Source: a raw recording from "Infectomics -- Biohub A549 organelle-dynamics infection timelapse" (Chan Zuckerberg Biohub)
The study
Live A549 human lung adenocarcinoma cells carrying fluorescent organelle reporters are filmed on Mantis, a combined label-free and light-sheet microscope, with or without virus. With this marker the archive has uninfected control fields (8, wells B1 and B3) and dengue virus fields at MOI 5 (8, wells B2 and C2).

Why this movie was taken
It is one uninfected control field, with no virus or vehicle added, for comparison with the dengue wells. Top: fluorescence, green = G3BP1, a cytosolic protein that gathers in stress granules when they form. Magenta is reserved for a viral sensor, but these cells appear to lack it and only background is expected there. Bottom: label-free phase of the same field, one plane. 125 frames, 10 min apart, 4.5 to 25.17 h after the other wells of the plate were infected; 0.177 µm per pixel. Fluorescence is a projection that may not span the full cell depth, with gamma 0.7 and fixed contrast; the brightest parts can saturate. Bleaching, drift and focus are uncorrected. Fields of one well may overlap. The field was not chosen for any event.

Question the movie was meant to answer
Without virus, how do the cells' shape, movement, division and survival, and the brightness and distribution of G3BP1, behave over about 20 h?

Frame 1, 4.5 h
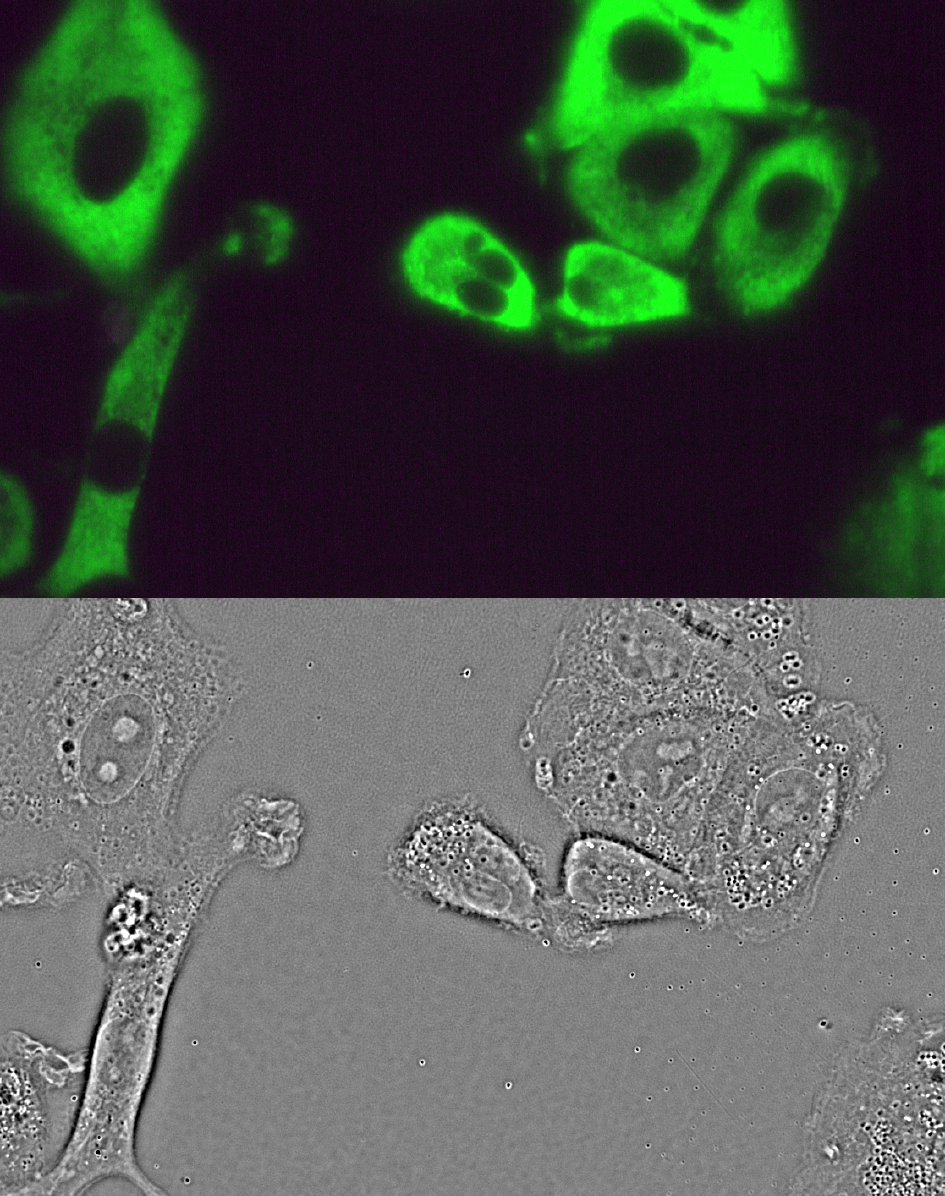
These are A549 lung epithelial cells, a migratory and dividing line, at rest with respect to stress. G3BP1 is an RNA-binding protein that normally stays dispersed in the cytosol. In other work, when translation initiation stalls, for example after eIF2α phosphorylation, untranslated mRNA is released from polysomes and G3BP1 condenses with it into stress granules, within minutes to an hour. This uninfected field sets the baseline for judging any such change in the dengue wells.

At present G3BP1 fills the cytoplasm diffusely and is excluded from the nuclei, with no clear stress granules, so translation is probably not broadly arrested. Its level differs widely between neighbours, probably through unequal reporter expression plus cell thickness: the two compact cells beside the cluster are bright partly because they are taller. They sit end to end and may be recent daughters, though no division has been seen; one has several G3BP1-free compartments, perhaps a lobed or fragmented nucleus or vacuoles. Phase shows intact nuclei with prominent nucleoli, and many small vesicles or lipid droplets. The cluster cells lie spread against one another, while the elongated cell extends a process ending in a ruffled lamella, a sign of active actin-driven protrusion into open substrate.

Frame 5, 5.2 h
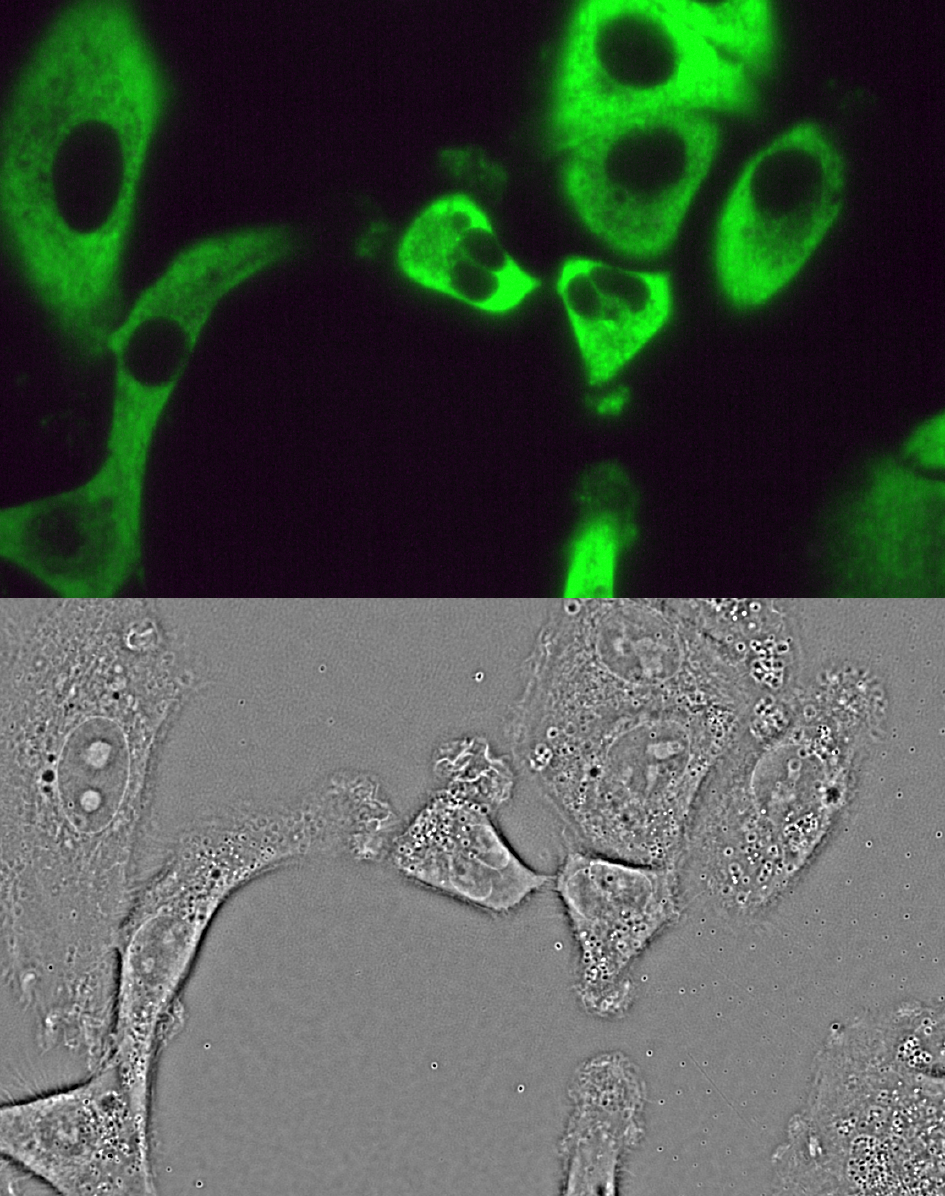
Without a stress trigger, these cells are mainly migrating: actin-driven protrusion goes first and the cell body is pulled after it. The elongated cell shows both steps. Its ruffled lamella has extended up to the nearer compact cell, and its nucleus has moved about 20 µm forward while the rear narrows, probably through actomyosin pulling. Another cell enters the field lamella first, its front advancing at roughly 35 µm/h. G3BP1 looks speckled in these ruffles, but the specks reshape with the folds, so they are probably cytosol in folded membrane rather than stress granules; G3BP1 elsewhere stays diffuse.

The compact pair touch at 5.0 h, then polarize apart, each pushing out a lamella in a different direction, with a thin link left between them. Both now clearly contain paired G3BP1-free compartments, which phase outlines as nucleus-like, so lobed or double nuclei look likelier than vacuoles. This fits sisters of a recent division, though the link could also be a retraction fibre. Faint viral-channel signal follows drifting debris.

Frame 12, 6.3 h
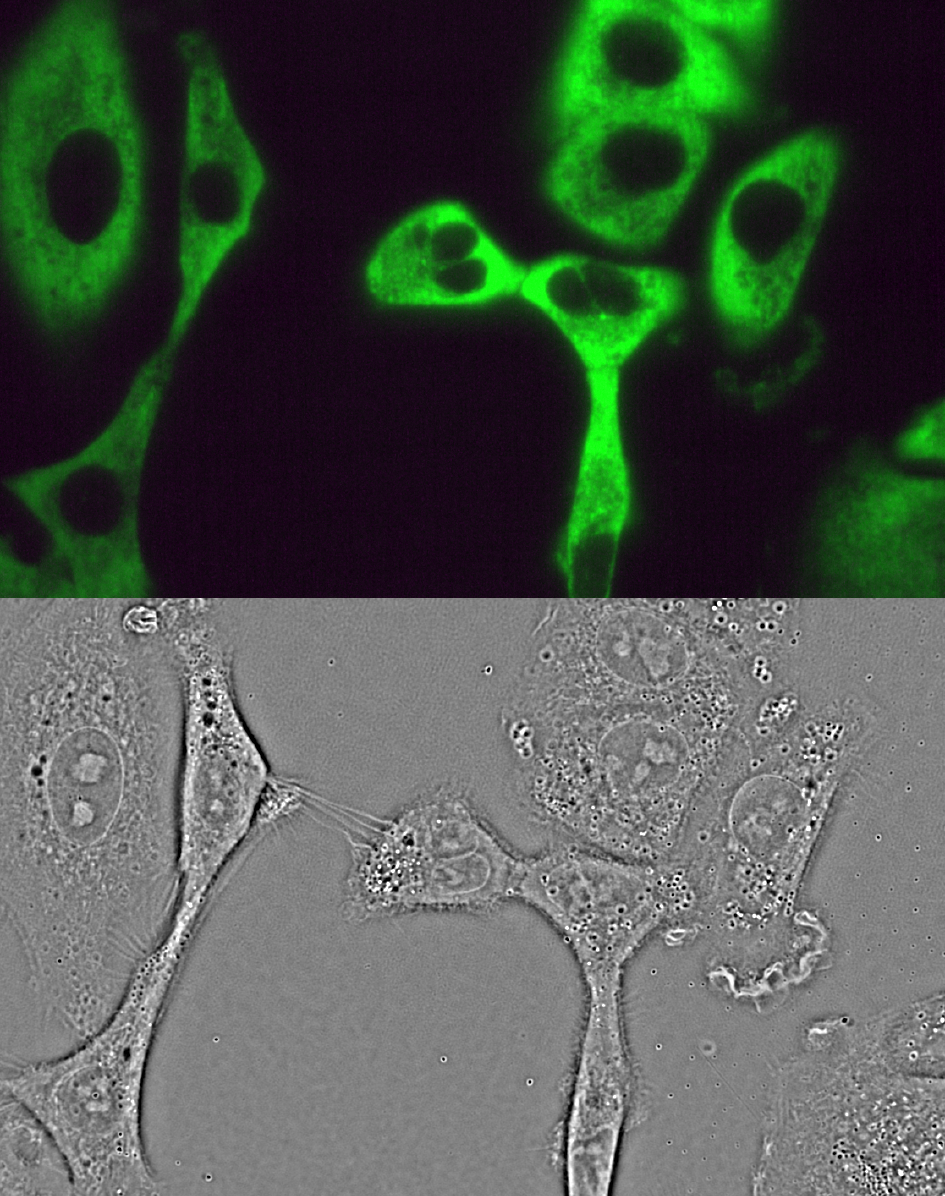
Contact is now steering these migrating cells. The elongated cell briefly touches the nearer compact cell, then builds a new ruffled lamella along the large flat neighbour. It pulls away, leaving taut retraction fibres where adhesions still hold, and its nucleus follows the new front by roughly 30 µm. This resembles contact inhibition of locomotion, in which contact shifts Rac-driven protrusion elsewhere, although a spontaneous turn is possible.

The cell entering from below instead stays attached: its front reaches the second compact cell by 5.8 h, ruffling there gives way to a junction, and a persistent border argues against fusion. The compact pair broaden their contact again, so their separation was reversible. Phase now shows two nucleolus-bearing nuclei in the first, so it is probably binucleate; the second could be binucleate or lobed. The oval cell to their side ruffles in shifting directions with little net travel.

G3BP1 stays mostly diffuse; a small persistent focus beside the second compact cell's nuclei is not a cell-wide stress-granule response.

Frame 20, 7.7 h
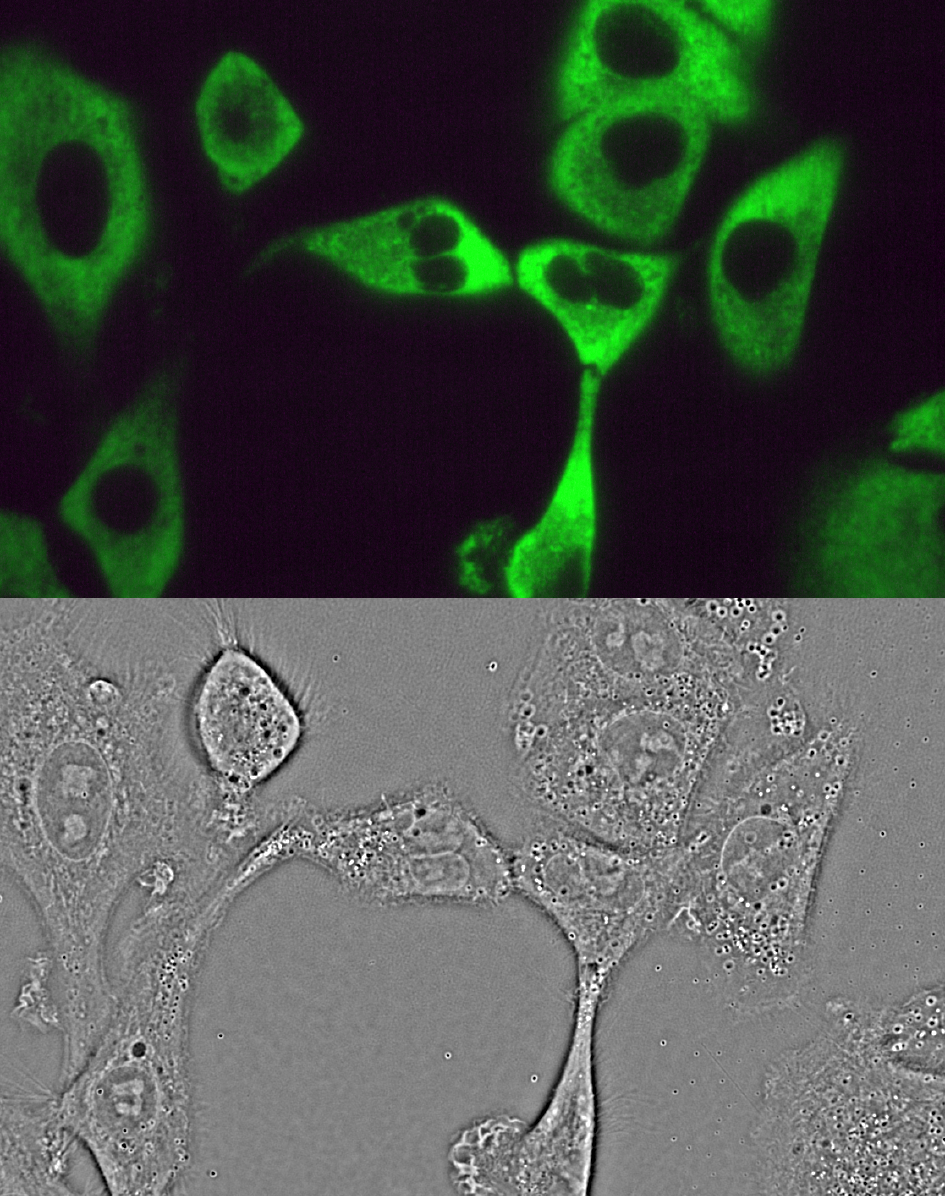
These cells are now repolarizing away from contacts, and adhesion decides which links survive. The cell that came in from below keeps its junction with the second compact cell but builds new ruffled lamellae at its far end. Its connecting neck thins to about half its width, as expected if protrusion now pulls against a holding junction, which would fit contact inhibition.

The elongated cell moves on, then loses its long tail between 7.2 and 7.3 h and becomes compact, probably as rear adhesions release. Its nucleus is now indistinct in both channels, so extra thickness or mitotic entry are both possible. A slender process of the lower neighbour emerges from beneath the departing cell from about 6.3 h, follows its retraction fibres across the gap and reaches the first compact cell by about 6.7 h, perhaps using the fibres as a track. The compact cell extends its own process to meet it.

The compact sisters' contact narrows to a point. G3BP1 stays diffuse, the lone focus persists, and no stress granule response appears despite this mechanical remodelling.

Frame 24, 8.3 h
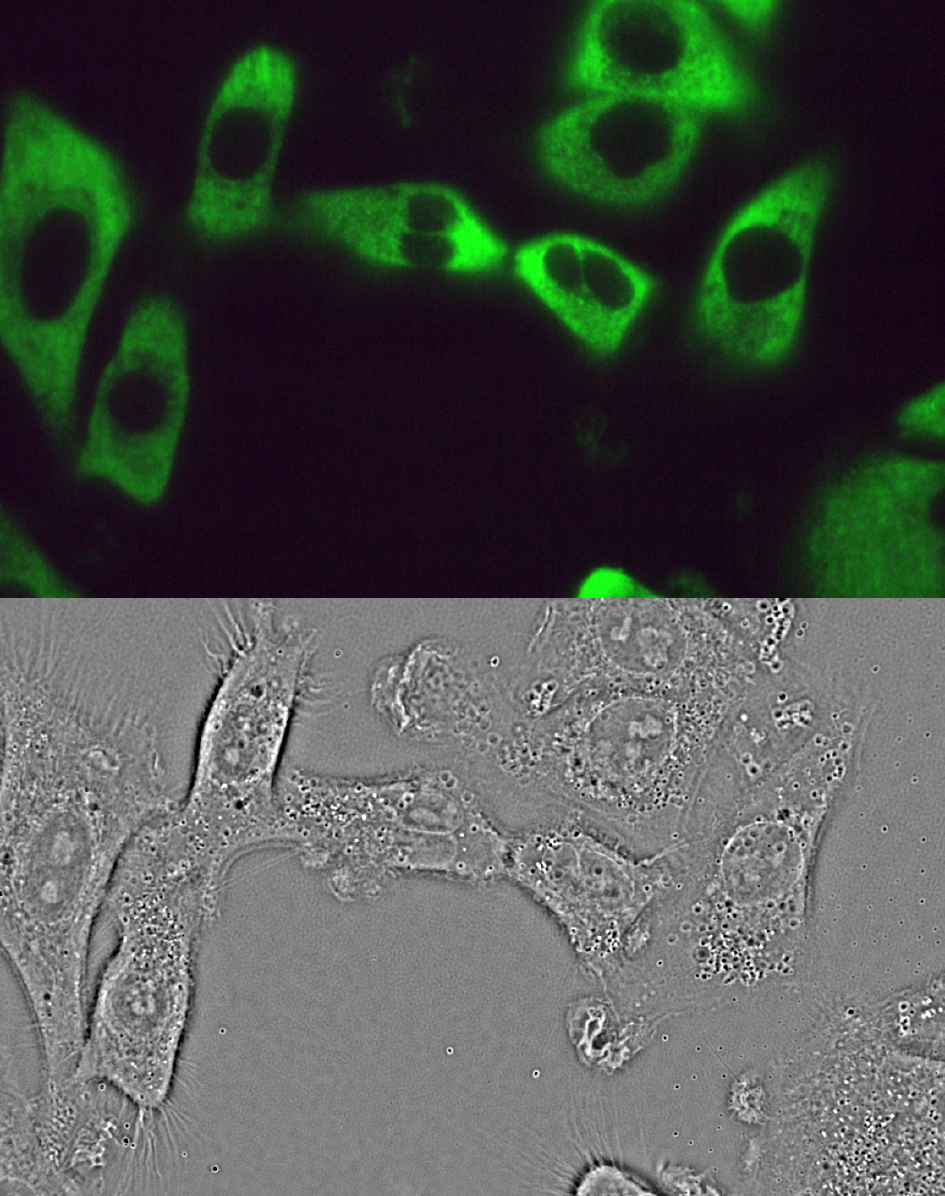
These cells are pulling free and re-spreading, and losing a contact does not leave them stressed. The cell from below, under tension from its own far-end protrusion, loses its junction with the second compact cell between 7.7 and 7.8 h. Its neck withdraws about 14 µm within 10 min, then more slowly as thin retraction fibres trail and the cell leaves the field. Fast-then-slow withdrawal fits elastic and actomyosin recoil of a stretched tail.

The formerly elongated cell spreads again, and its G3BP1-free nucleus with nucleoli reappears, so its compaction was thickening after tail release, not mitotic entry. The lower neighbour's nucleus advances about 17 µm toward its process while its rear withdraws, leaving retraction fibres.

By 8.3 h the lower cluster cell probably sends a ruffled lamella into open space, so even clustered cells can polarize. In the second compact cell, a G3BP1 septum now separates two compartments, favouring two nuclei. Tiny foci persist beside them, but G3BP1 otherwise stays diffuse.

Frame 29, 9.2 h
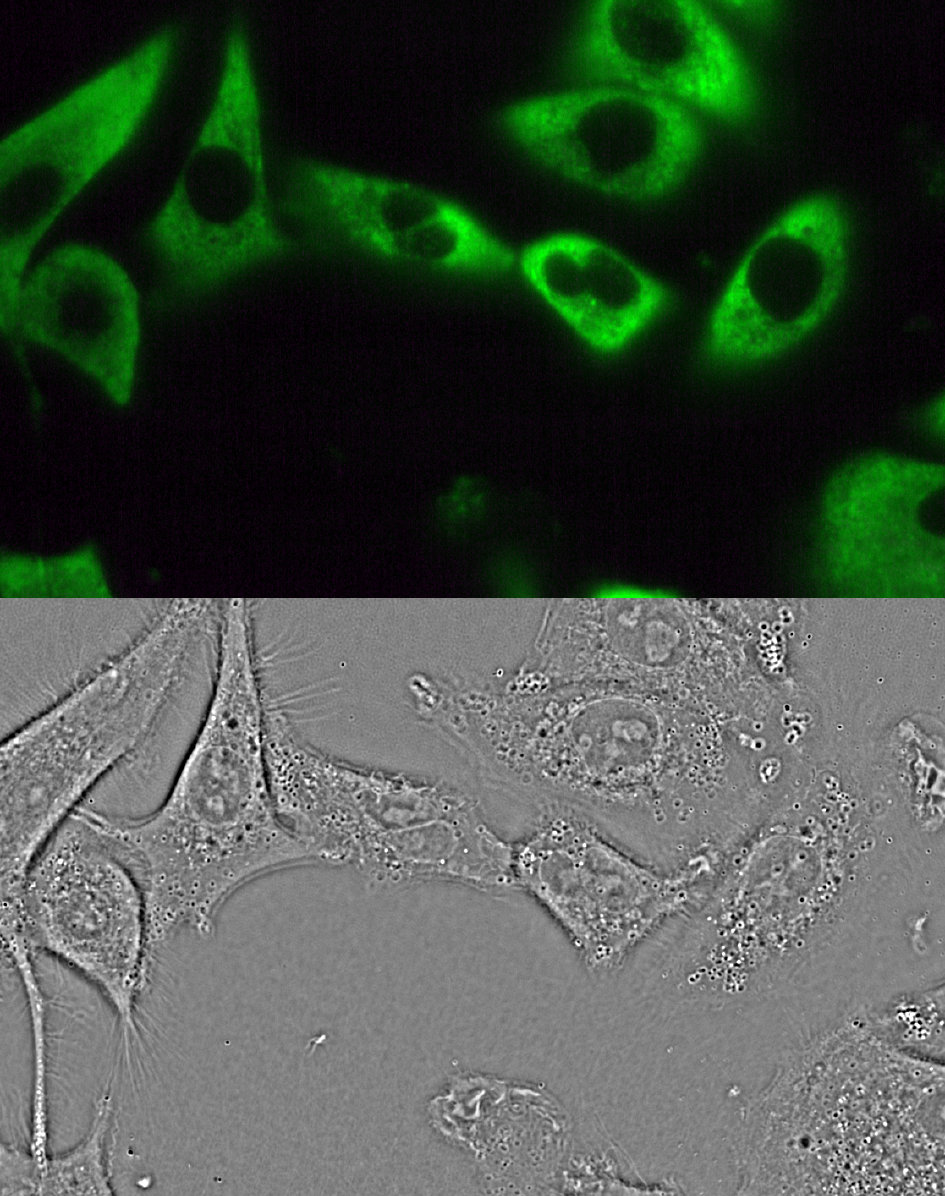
The left-hand group is rearranging as polarized migrants. The large flat neighbour extends its front away from the group, its nucleus follows by roughly 12 µm, and its rear narrows into a long, thin tail that phase still shows attached at 9.2 h. Front protrusion is evidently outpacing release of the rear adhesions.

The lower cell loses its upward process by about 8.8 h, after its tip has turned ragged. It then becomes compact and shifts beside that tail, trailing retraction fibres. Its nucleolus-bearing nucleus persists, so the blurred G3BP1 exclusion probably reflects thickening rather than mitosis.

The formerly elongated cell's spreading base, filled with G3BP1 from 8.5 h, now takes over the bridge to the first compact cell that the lower cell's process had made. The lower cluster cell's lamella collapses to a narrow process, a failed or redirected protrusion.

The second compact cell's septum fades, reopening lobed versus overlapping nuclei. G3BP1 stays diffuse apart from its small focus, with no stress-granule response.

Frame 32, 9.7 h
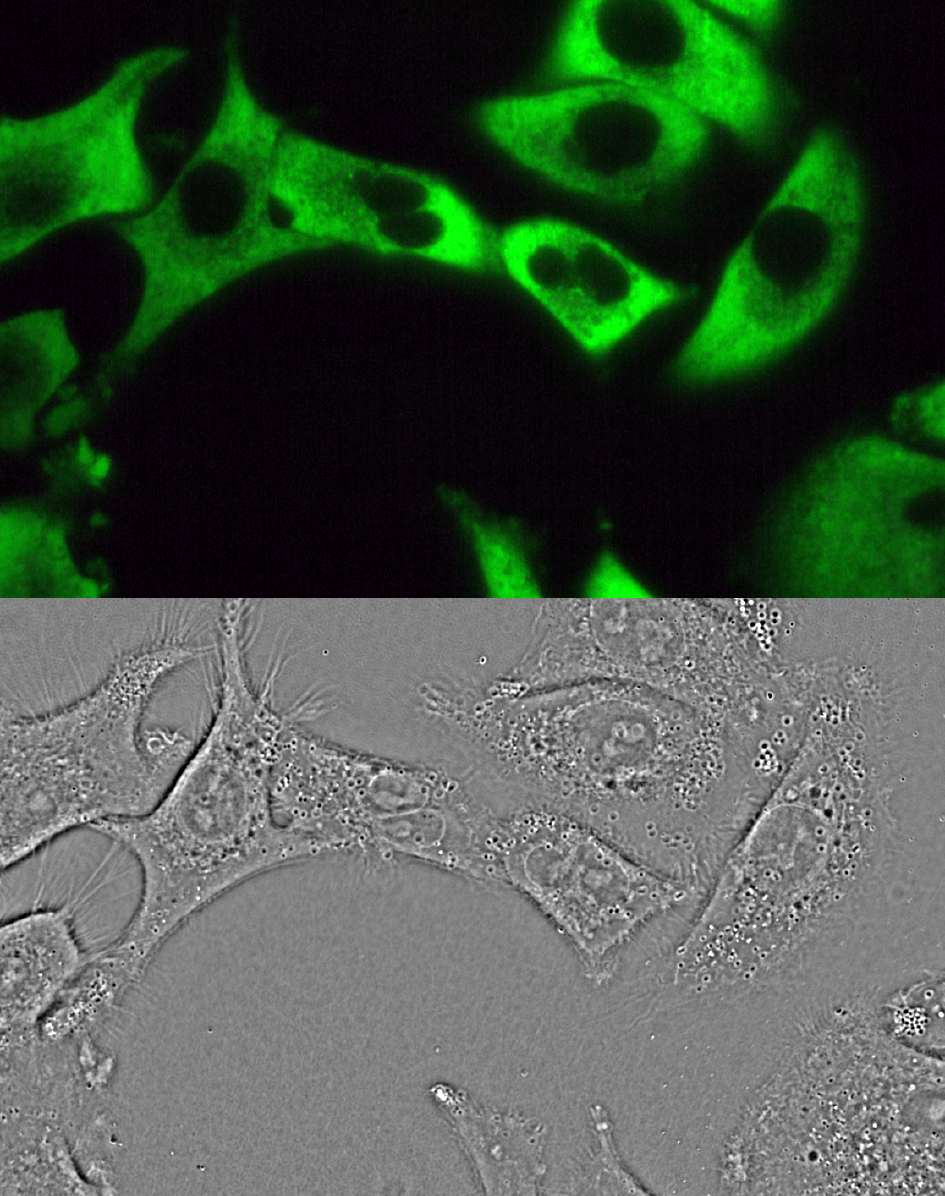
The tension in the left-hand group now resolves by tail release and new protrusion. The large flat neighbour's thin tail is gone from view by 9.3 h, probably released from its adhesions. By 9.7 h its pointed front has become a broad, curved lamella meeting the formerly elongated cell. The lower cell withdraws from that cell, leaving retraction fibres and ragged membrane, while the formerly elongated cell extends a long process behind it.

The formerly elongated and first compact cells press closer, but a distinct border and a small gap remain, consistent with separate cells. Their smooth concave free edge suggests contractile tension between anchored ends. A G3BP1 septum separates the first compact cell's two phase-outlined nuclei, strengthening binucleation. The oval cell stretches from about 36 to 50 µm, becoming a crescent with a thin lamella along its convex side.

G3BP1 specks cluster in a withdrawing process below, then largely fade by 9.7 h, so folded cytoplasm is likelier than stress granules. Brightness shifts partly follow focus; elsewhere G3BP1 stays mostly diffuse.

